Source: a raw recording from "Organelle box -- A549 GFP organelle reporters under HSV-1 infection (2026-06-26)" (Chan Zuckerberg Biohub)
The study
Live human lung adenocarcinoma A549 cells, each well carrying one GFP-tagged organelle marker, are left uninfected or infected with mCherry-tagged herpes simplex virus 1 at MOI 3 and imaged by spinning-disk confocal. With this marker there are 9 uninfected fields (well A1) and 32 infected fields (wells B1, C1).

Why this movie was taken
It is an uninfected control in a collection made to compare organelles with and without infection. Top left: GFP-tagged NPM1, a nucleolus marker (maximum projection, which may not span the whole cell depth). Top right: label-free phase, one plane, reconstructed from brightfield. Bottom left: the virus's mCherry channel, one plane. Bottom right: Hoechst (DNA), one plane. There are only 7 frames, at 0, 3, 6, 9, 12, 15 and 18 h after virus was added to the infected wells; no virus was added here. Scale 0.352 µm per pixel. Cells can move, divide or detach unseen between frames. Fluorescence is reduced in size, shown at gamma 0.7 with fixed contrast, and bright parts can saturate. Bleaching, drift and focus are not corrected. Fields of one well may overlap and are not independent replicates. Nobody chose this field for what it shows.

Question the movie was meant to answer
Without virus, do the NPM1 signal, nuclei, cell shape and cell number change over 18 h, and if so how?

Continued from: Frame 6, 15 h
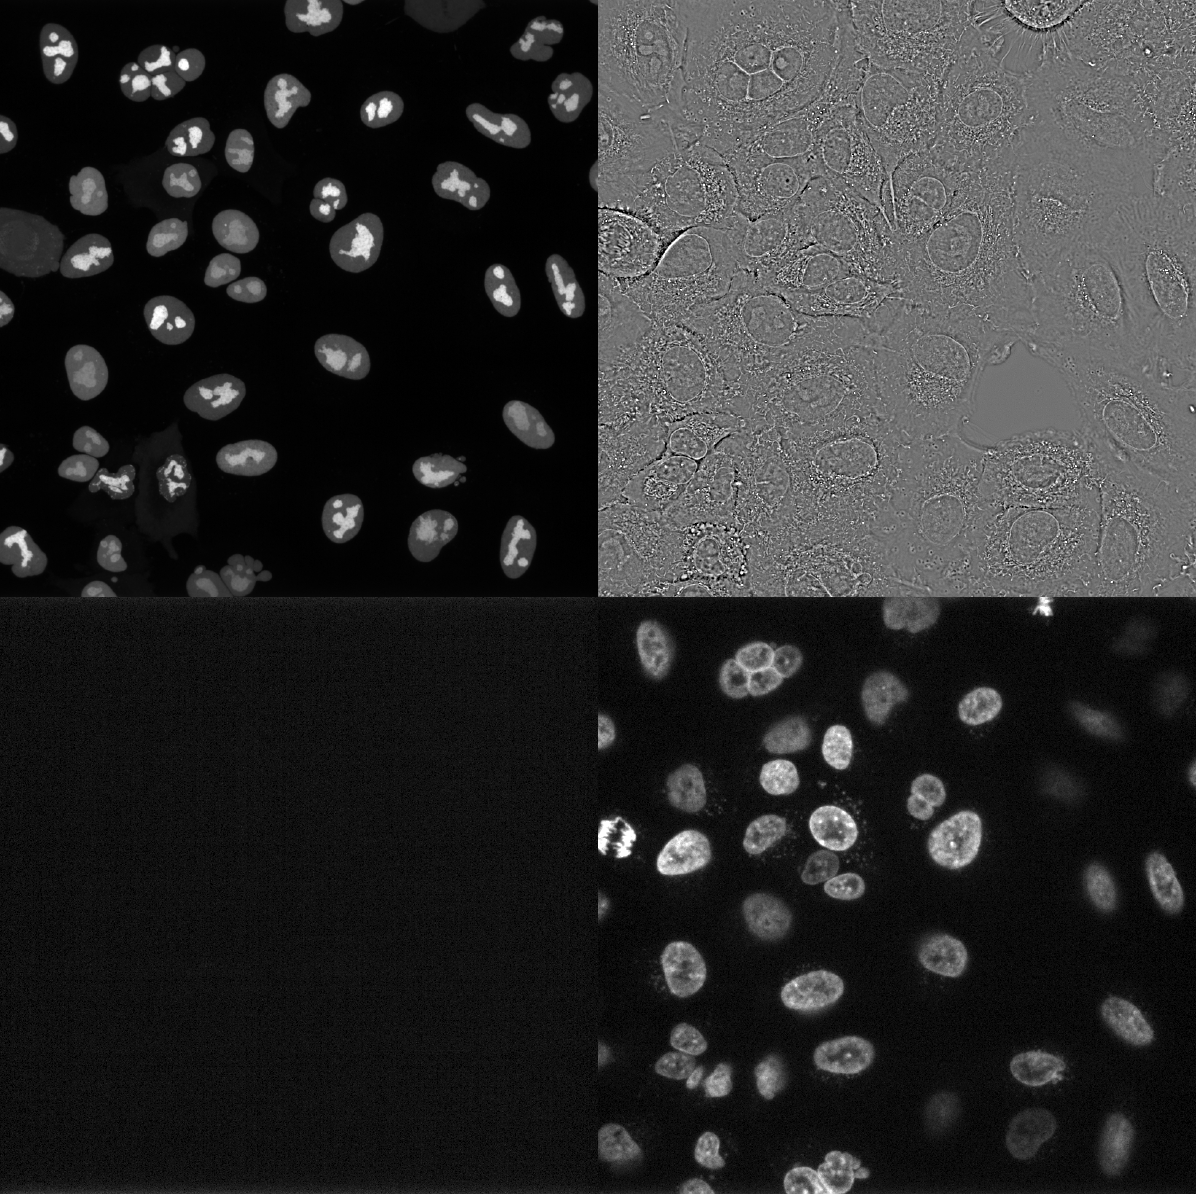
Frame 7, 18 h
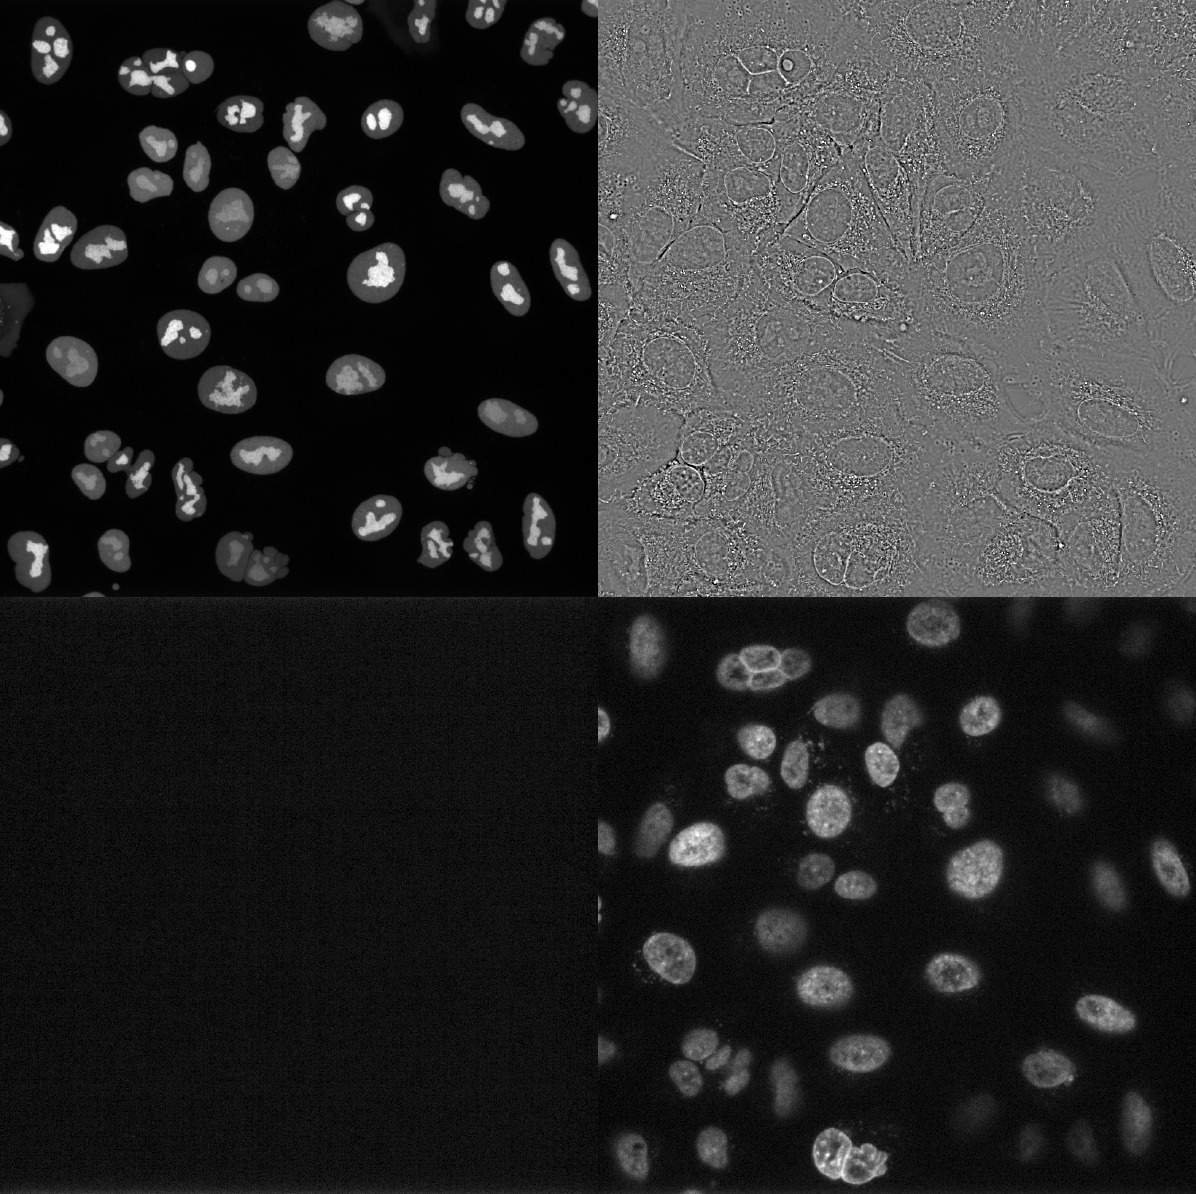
The cells that were in or near mitosis at 15 h are rebuilding interphase nuclei. A lower-right nucleus has become two, its probable daughters, with irregular NPM1 bodies and no visible cytoplasmic pool. The rounded top-edge cell is probably now the two nuclei there, one still surrounded by faint NPM1. A cell cut by the left edge, just below the site of the 15 h anaphase, has NPM1 throughout its cytoplasm and compact chromatin at the border; it may be one of that cell's daughters.

The lower-left daughters have cleared their cytoplasmic NPM1, but one stays lobed and elongated and the other lies beside a small separate nucleus with its own NPM1 body. Their lobed parent probably segregated chromosomes unevenly, and a fragment carrying active rDNA could make that extra nucleolus. The pair below them has also cleared its pool, leaving the tiny NPM1-positive body beside it. Nearer the centre, a nucleus has enlarged by almost a fifth and its NPM1 has become ragged, perhaps before mitosis.

The gap is almost closed. Over 18 h, then, uninfected cells divided, spread and migrated; NPM1 dispersed around mitosis and returned, while nucleoli dimmed modestly but stayed assembled. Abnormal nuclei persisted, with no clear death and no mCherry.

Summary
These uninfected A549 cells keep making ribosomes except around mitosis, when nucleoli come apart and are rebuilt. In interphase, NPM1 concentrates in the outer nucleolar layer over a dimmer nucleoplasmic pool, the pattern in most nuclei from 0 to 18 h. In other work, mitotic kinase activity silences rRNA synthesis and many nucleolar proteins are released (PMC4449194); after division, prenucleolar bodies gather NPM1 back around active rDNA.

The movie samples this cycle. A pair with cytoplasmic NPM1 at 3 h had probably just replaced a single lower-edge nucleus, and one of the pair had compact nucleoli by 6 h. One nucleus had nearly uniform NPM1 and clumped chromatin at 6 h, then was probably two nuclei with nucleoli by 9 h. Another newly divided pair at 9 h had cytoplasmic NPM1 and fine nuclear granules, but compact nucleoli by 12 h. A metaphase cell at 12 h had probably become two nuclei with nucleoli by 15 h. Two more cells were in mitosis at 15 h, and new daughter nuclei were present at 18 h. Meanwhile cells spread and migrated, closing most of the gap by 6 h. Multilobed and blebbed nuclei persisted.

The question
Yes, though mostly through growth and division. Comparing 0 and 18 h, nuclei rise from just over 30 to about 50, counting those cut by the edges; migration contributes, but divisions seen from 3 h onward show that proliferation does too. Cells change from separated islands to a nearly continuous sheet: bare area falls from about 25% to 12% at 3 h, 4% at 6 h and almost none at 18 h, and rounding is brief and mostly mitotic. Nucleoli stay assembled, and NPM1 dispersal is confined mainly to cells in or near mitosis, but NPM1 brightness is not constant. Median nuclear brightness falls by about a fifth, mostly by 6 h, and somewhat less in two other uninfected fields of this well. Dilution as nuclei spread or enlarge, division and bleaching could all contribute, and saturation at 0 h hides part of the drop. In one infected field from another well, it falls by half and nucleolar NPM1 disperses in most cells. Some nuclei were already abnormal at 0 h. The movie answers clearly for this field, partly for the condition: fields of one well are not independent, and 3 h gaps can hide brief events, including deaths.

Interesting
1. The cell with clustered nuclear lobes stays undivided in every frame, yet each lobe keeps NPM1 bodies, and the cluster loosens from a rosette toward a row, its length-to-width ratio rising from about 1.3 at 12 h to 2.4 at 18 h. It may be arrested but still making ribosomes. Persistence is certain; arrest is a guess. EdU, p21 staining and longer imaging would test arrest, and 5-ethynyluridine labelling would test rRNA synthesis.

2. A small separate nucleus beside the lower-left daughters, visible with Hoechst at 15 h and carrying its own NPM1 body at 18 h, may contain rDNA from uneven segregation. Confidence is moderate for missegregation, low for active rDNA. rDNA FISH, UBF and lamin staining, with frequent imaging, would test it.

3. Probable sisters often share similar NPM1 brightness, such as the dim central-left pair from 9 to 18 h, while unrelated neighbours differ widely. Tagged-protein level may be inherited through division. Confidence is moderate, as saturation and uncertain lineage limit it. Lineage tracking with unsaturated intensities would test this, and whether expression alters nucleolar shape.

